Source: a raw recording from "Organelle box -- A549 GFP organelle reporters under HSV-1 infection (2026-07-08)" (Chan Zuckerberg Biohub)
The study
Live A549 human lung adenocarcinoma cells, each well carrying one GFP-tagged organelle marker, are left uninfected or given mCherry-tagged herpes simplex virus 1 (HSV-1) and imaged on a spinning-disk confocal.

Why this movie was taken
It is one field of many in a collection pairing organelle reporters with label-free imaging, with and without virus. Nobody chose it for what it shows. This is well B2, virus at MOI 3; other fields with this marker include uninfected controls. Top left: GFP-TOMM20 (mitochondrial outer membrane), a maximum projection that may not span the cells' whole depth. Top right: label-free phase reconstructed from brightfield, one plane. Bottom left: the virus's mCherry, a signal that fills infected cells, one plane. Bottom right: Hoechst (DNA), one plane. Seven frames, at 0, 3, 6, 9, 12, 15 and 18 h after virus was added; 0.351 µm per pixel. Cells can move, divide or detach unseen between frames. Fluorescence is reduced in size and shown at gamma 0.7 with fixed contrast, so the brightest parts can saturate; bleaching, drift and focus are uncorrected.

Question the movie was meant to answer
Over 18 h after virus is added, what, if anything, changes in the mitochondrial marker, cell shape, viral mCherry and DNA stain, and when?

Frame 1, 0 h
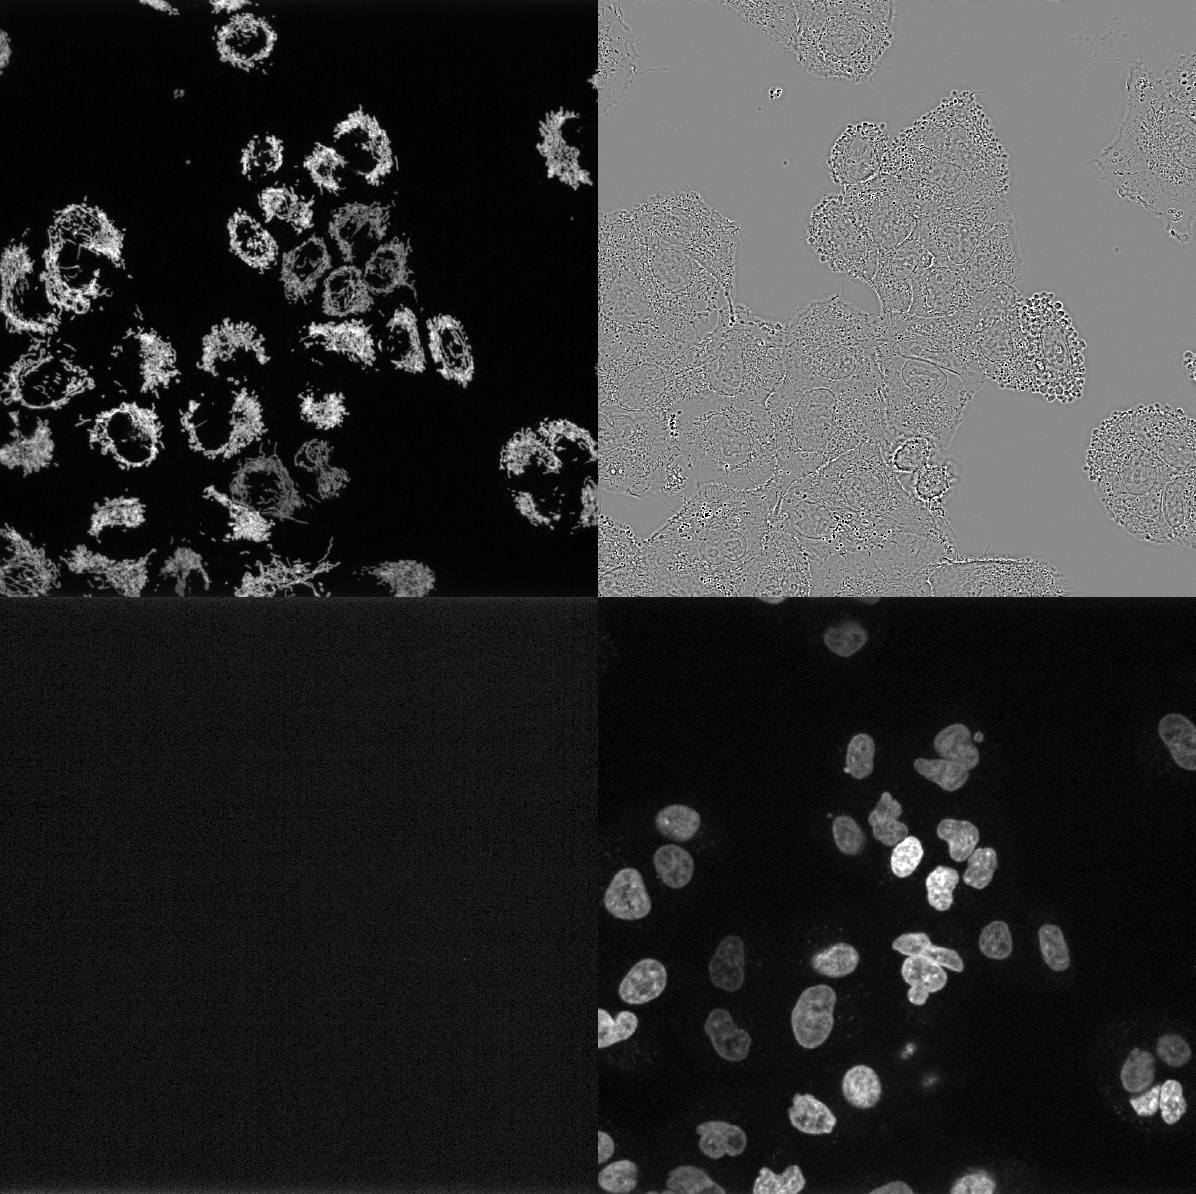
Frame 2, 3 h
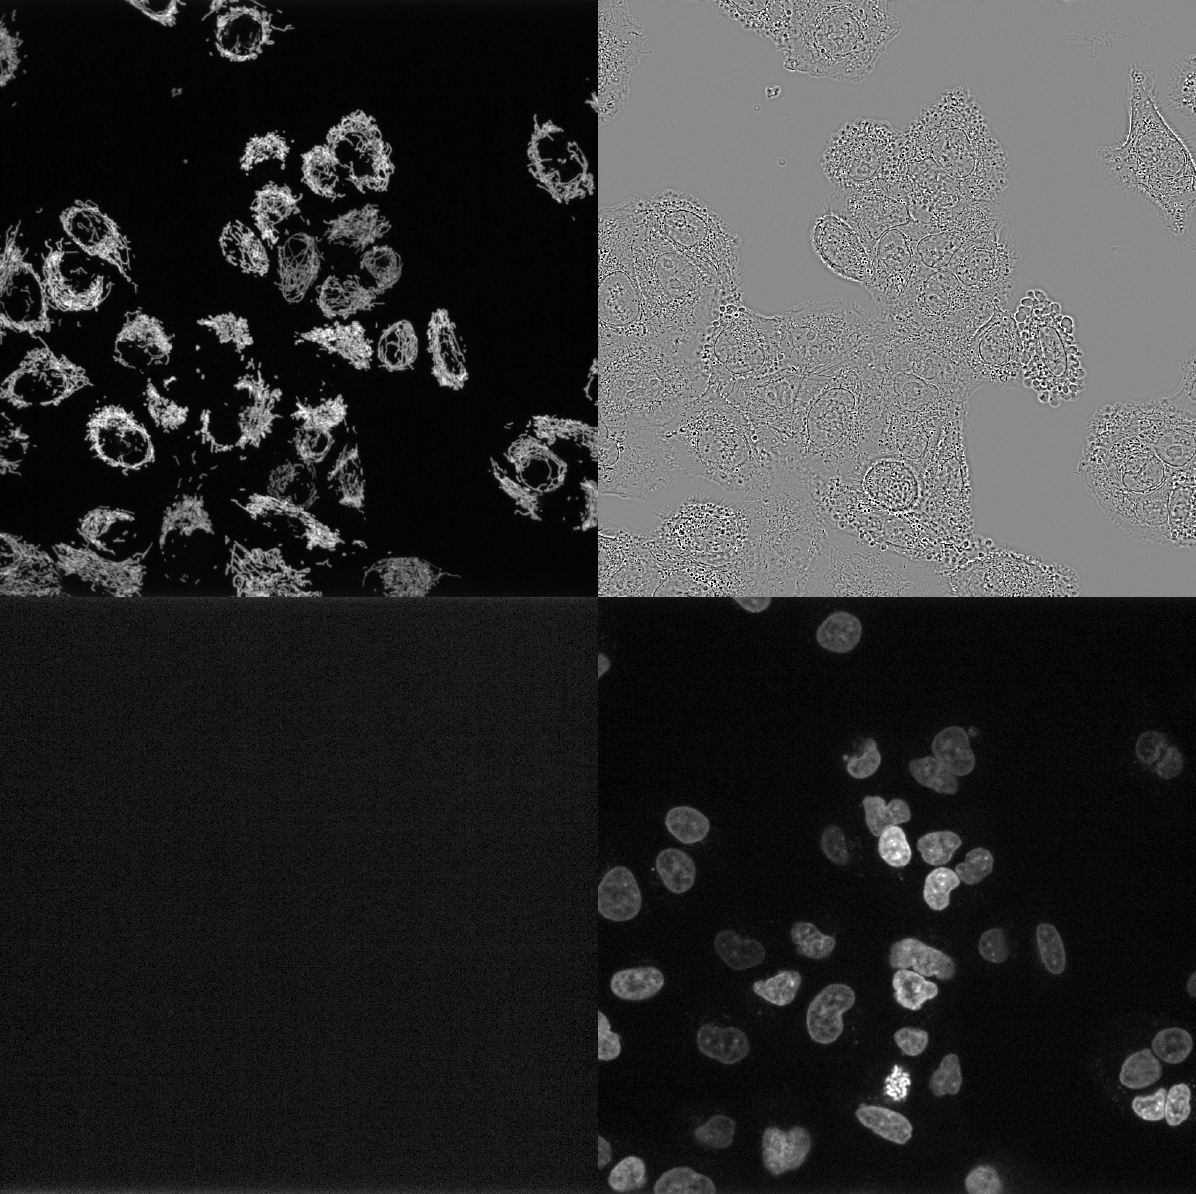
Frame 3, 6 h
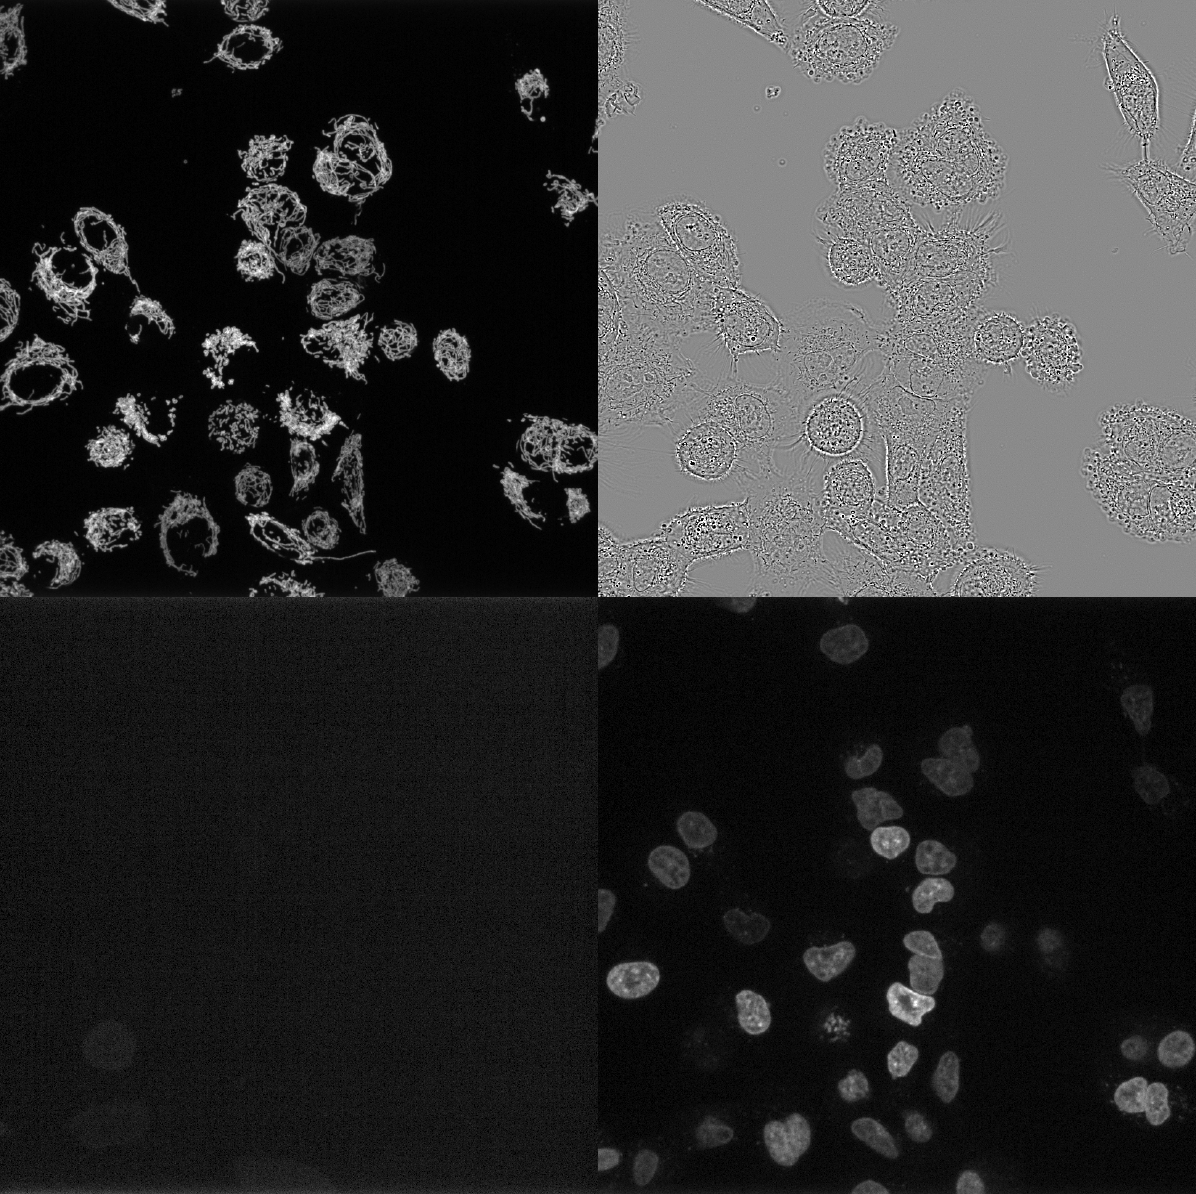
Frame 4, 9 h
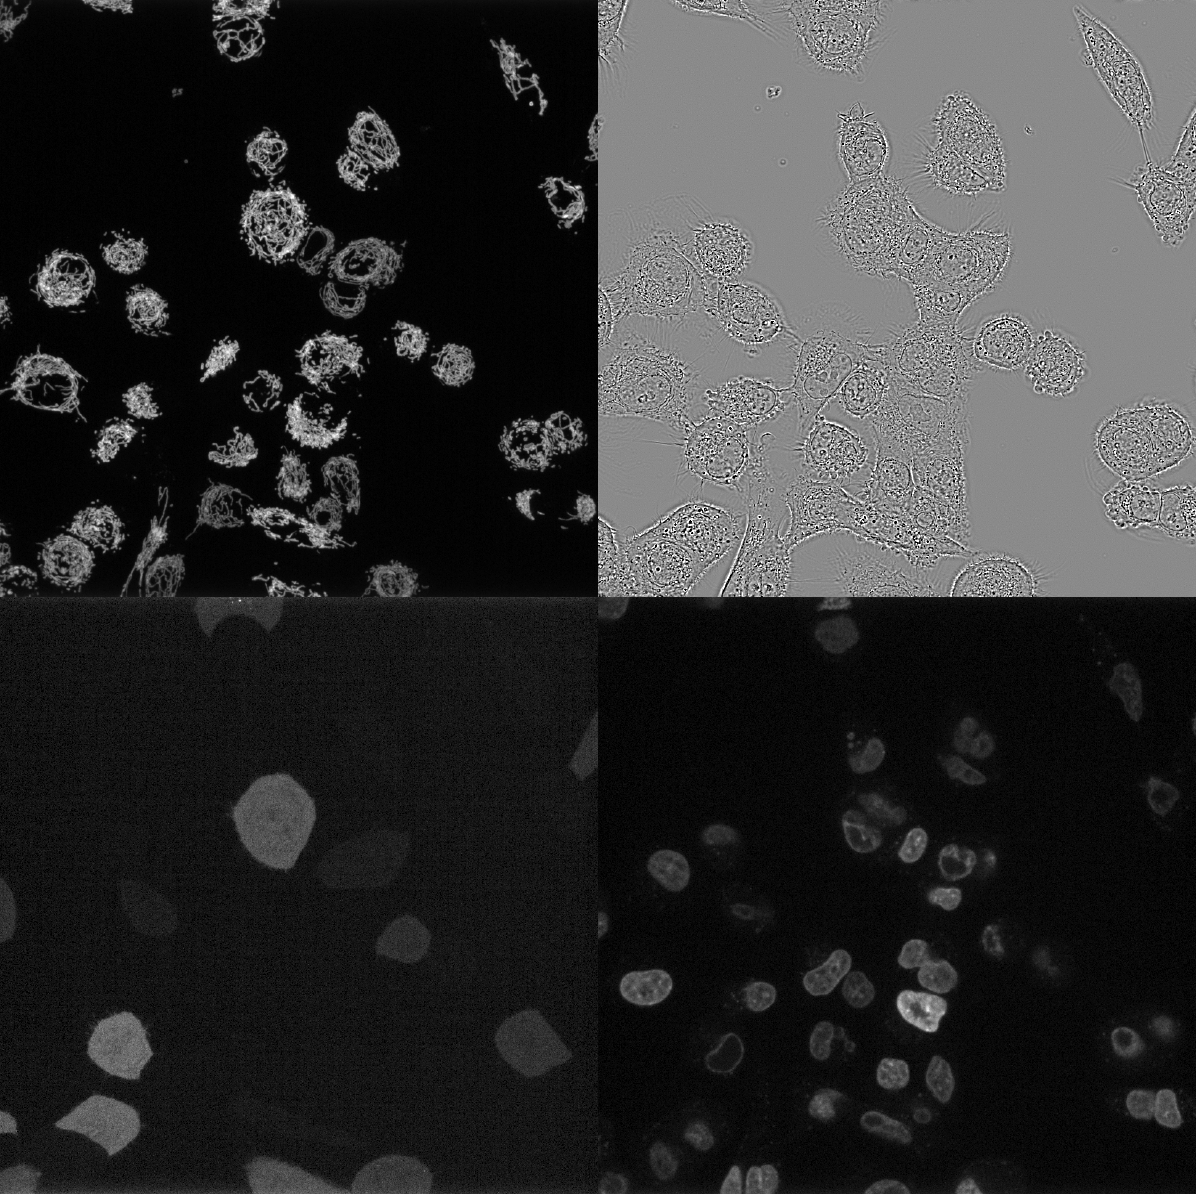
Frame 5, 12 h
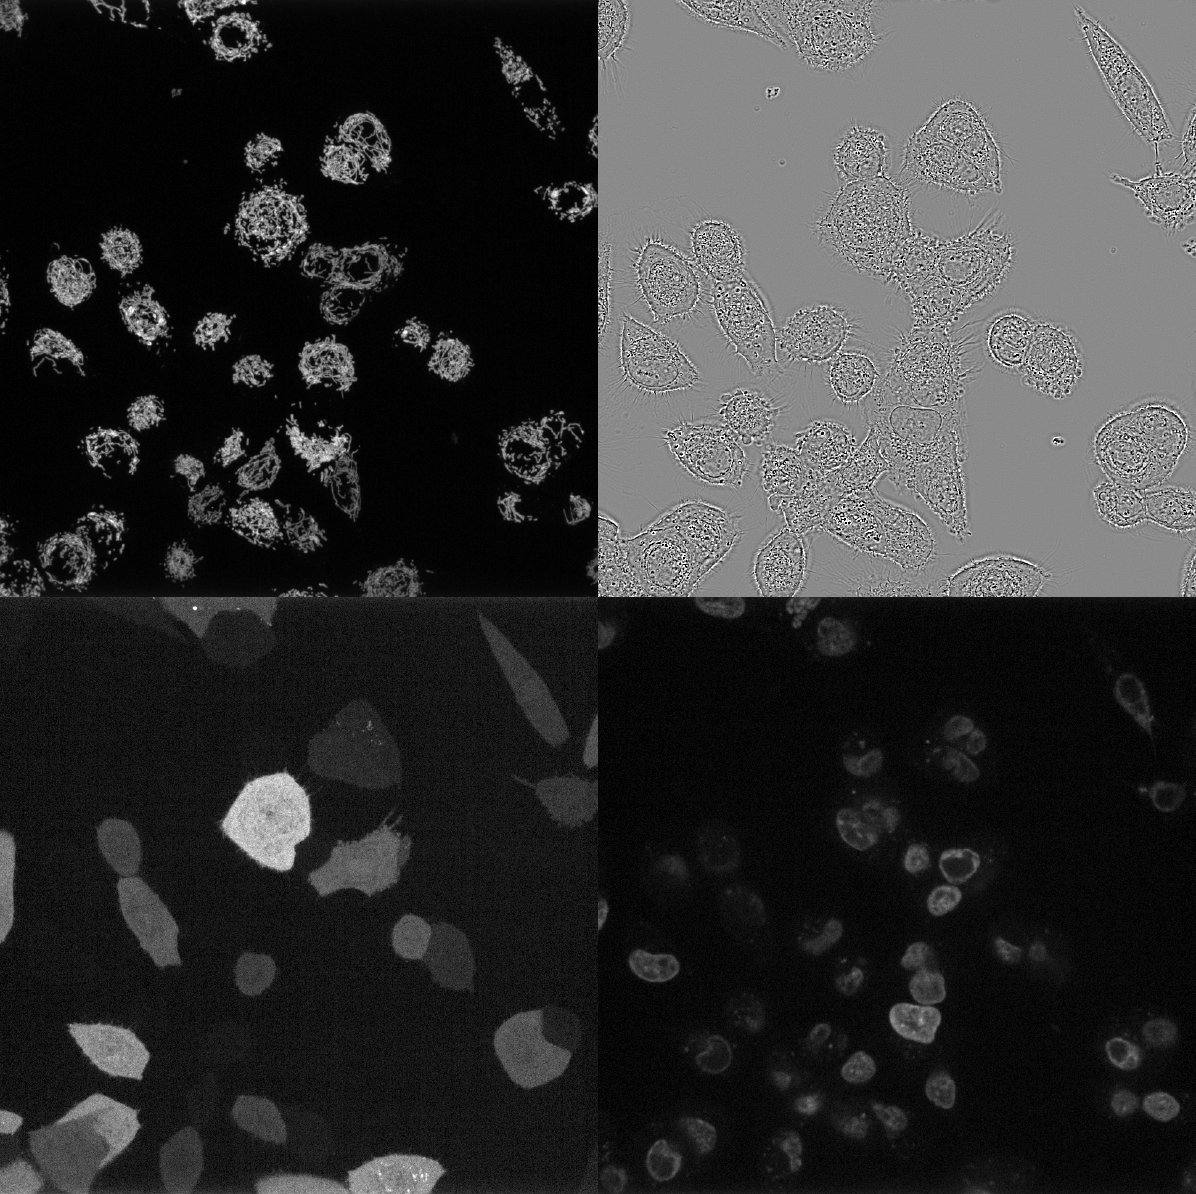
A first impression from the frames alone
Mitochondria elongate before or around the first detectable mCherry, then fragment as expression spreads. Frames: short, grainy mitochondria at 0 h become long tubules by 3 to 6 h, when at most three or four cells show mCherry, and then break into grains from 9 to 12 h onward. The notes record free tubule ends of 13.8, 10.9 and 16.7 per 35 µm of network at 0, 6 and 18 h. Three uninfected fields lack the 6 h drop, and two other infected fields repeat both the elongation and the later rise. Known from other work: elongation (PMC9262197) and fragmentation (PMC8609356) have been reported separately. Inference: an early response to entry or immediate-early genes favours fusion, and a later viral step favours fission. The inoculum itself could cause the early phase.

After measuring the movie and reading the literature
Mitochondria lengthen, then shorten again, during herpes infection
In 3 of 3 fields of lung cells given herpes simplex virus, mitochondria first formed longer, more connected threads before most cells showed the viral glow, then broke into shorter pieces as the glow spread, while 3 of 3 uninfected fields lacked a clear early lengthening; the cause is untested.

Mitochondria constantly join and divide, and herpes simplex virus 1 has been reported both to lengthen and to fragment them. Here both appear in order, in 3 of 3 infected fields (two wells); the lengthening is not significant in any of 3 uninfected fields (two wells). Why is untested: there is no inactivated-virus or virus-free-inoculum arm, no z-stack and no fusion or fission protein in the data.

At 0 h many cells hold short, curled mitochondria. By 3-6 h many show long thin tubules; by 15-18 h the same cells hold short, scattered pieces. Free ends per 35 µm fall from 14.8 to 12.5 by 6 h and rise to 17.5 by 18 h; a second detector gives 8.2, 6.1, 8.5.

Several results limit this. With the second detector the 18 h value only returns to the 0 h level, and it is below uninfected cells (9.0 vs 9.8), so extra fragmentation is visible but not established. One control rises late and another rises across 18 h. After blurring, the late rise in one of three infected fields is no larger than in controls.

Could the imaging produce it? Gain, noise, threshold and bleaching do not. Infected frames sharpen early, which could lower the ends somewhat, but sharpening continues while ends rise. The maximum projection hides ends where mitochondria overlap, and covariates halve the dip. Cells matched for area and compactness keep it (9.3, 6.9, 9.3 at 0, 6, 18 h; controls 9.0-10.1). Projection is probably a contributor and is not excluded.

Timing is the most informative part. At 6 h, 121 cells without detectable mCherry already have fewer ends than 166 control cells (6.9 vs 9.2). In 4 of 4 hand-chosen boxes (5 cells) the minimum precedes mCherry; ends rise in the first mCherry frame in 3 and one frame later in 1. One of these boxes also rose briefly before any mCherry. Across cells the link is modest (0.34 per ln unit, CI 0.18-0.50) and not significant at 15-18 h. Three-hour sampling cannot order break-up and reporter finely.

The late phase would fit published OPA1 and MFN2 changes at 16 h. The early phase could be virus, innate signalling, stress or inoculum.

The record has no paper. The nearest opened paper, PMC11045090, reports elongation at 4-12 h but reads its counts as early fragmentation then fusion. What remains new is the order elongation, then shortening, in living cells. Denser z-stacks aligned to each cell's mCherry onset, with inactivated virus, would decide.

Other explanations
1. Focus, bleaching or display. Against: gain x0.8/x1.3, noise and five detector settings keep the 6 h dip; tubule width is flat at 0.97-1.05 µm; bleaching by 6 h is alike (119 to 108 infected main, 123 to 111 control A2_8). For: added blur of sigma 1 raises ends by 3.2-5.6, and infected sharpness rises early (main 0.94 to 1.00 by 6 h) while controls stay nearly flat, so a slightly softer 0 h frame could inflate its ends. Sharpness keeps rising to 18 h while ends rise, so it cannot make the whole V; the measure also depends on mitochondrial shape. About 8%.
2. Projection, rounding and crowding. The maximum projection may omit depth, and overlap hides ends. Covariates shrink the fall from 2.1 to 1.0, though one covariate, skeleton density, is partly the outcome. Against: area- and solidity-matched cells keep the fall (9.25 to 6.88); ends rise again while cells stay small (medians 1872-2115 px at 18 h); long separate tubules are visible in flat cells. Contributes; 15-20% as main cause. The z-stacks needed to settle it are not supplied.
3. Inoculum, medium change, handling or well position: not excluded; treatment of controls is not stated. Early phase only. About 35%.
4. Innate signalling (RIG-I/MAVS, interferon) or stress-induced hyperfusion: fits a field-wide change before mCherry; MAVS-linked elongation is proposed in PMC7948757, early translation shutoff in the abstract of PMC6070287. Untested.
5. Cell loss or replacement: against, cells followed in place and segmented counts near constant (main 40 to 37). Under 5%.
6. Late change is culture ageing, phototoxicity or death. For: A2_8 rises late and D2_8 rises overall. After sigma-1 blur the late rise in C2_9 (13.0 to 13.6) is no bigger than in controls. Against: main and C2_13 still rise after blur by 2.5 and 2.1, and the early-mCherry cell breaks up first. About 20%.

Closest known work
NEAREST: PMC11045090 (passages opened): HSV-1 in fibroblasts by soft X-ray tomography and SBF-SEM; elongated mitochondria at 4 and increasingly 8 hpi, longer at 8 and 12 hpi (2.0 to 2.8-2.9 µm). Same: early elongation. Differs: the authors read their counts as early fragmentation then late fusion, the reverse order, in fixed populations ending at 12 h. Left as new: the order elongation then shortening, in living cells followed to 18 h.
PMC9262197 (passages opened): U2OS at 9 hpi; longer, more branched mitochondria at early and late stages; no later fragmentation.
PMC7948757 (passages opened): staged HSV-1 in HFF, TOM20, to 9.5 hpi; individual mitochondria become networks joined by long tubules late in the staging; no fragmentation in the passages read.
PMC13585023 (passages opened; 2026 preprint): at 16 h a smaller network, OMA1 cleaves OPA1, MFN2 falls. Late phase with a mechanism; no early elongation in the passages read.
PMC8609356 (passages opened): fragmentation in THP-1 versus heat-inactivated virus. Late phase only.
PMC6132932 (passages opened): HaCaT at 2, 24, 48 h; branches per network lower (not significantly) already at 2 h, complete fragmentation at 48 h; no elongated phase.
Abstracts only: PMC6070287, PMC7920353 (influenza elongation).

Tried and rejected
The first per-cell mCherry test read the Hoechst panel; discarded and replaced by checks. Isolated-object length and tubule width did not discriminate. Rank correlation of mCherry with ends within a frame is weak: pooled, significant only at 12 h (rho 0.22, p=0.018), and single movies mostly null. The dose relation is not monotonic: at 15 h 9.14 at mCherry 45-90 against 8.75 above 90; at 18 h 9.31 at 26-45 against 8.98 above 90. In 1 of 4 boxes (main left) ends rise to 7.5 at 9 h before any mCherry; the C2_9 ring cell hardly differs at 6 h (6.4 vs 6.9). Dense clumps are poorly skeletonised, so absolute values depend on the detector. Boxes were drawn by hand, not at random, and may include neighbours. Infected sharpness drifts upward.

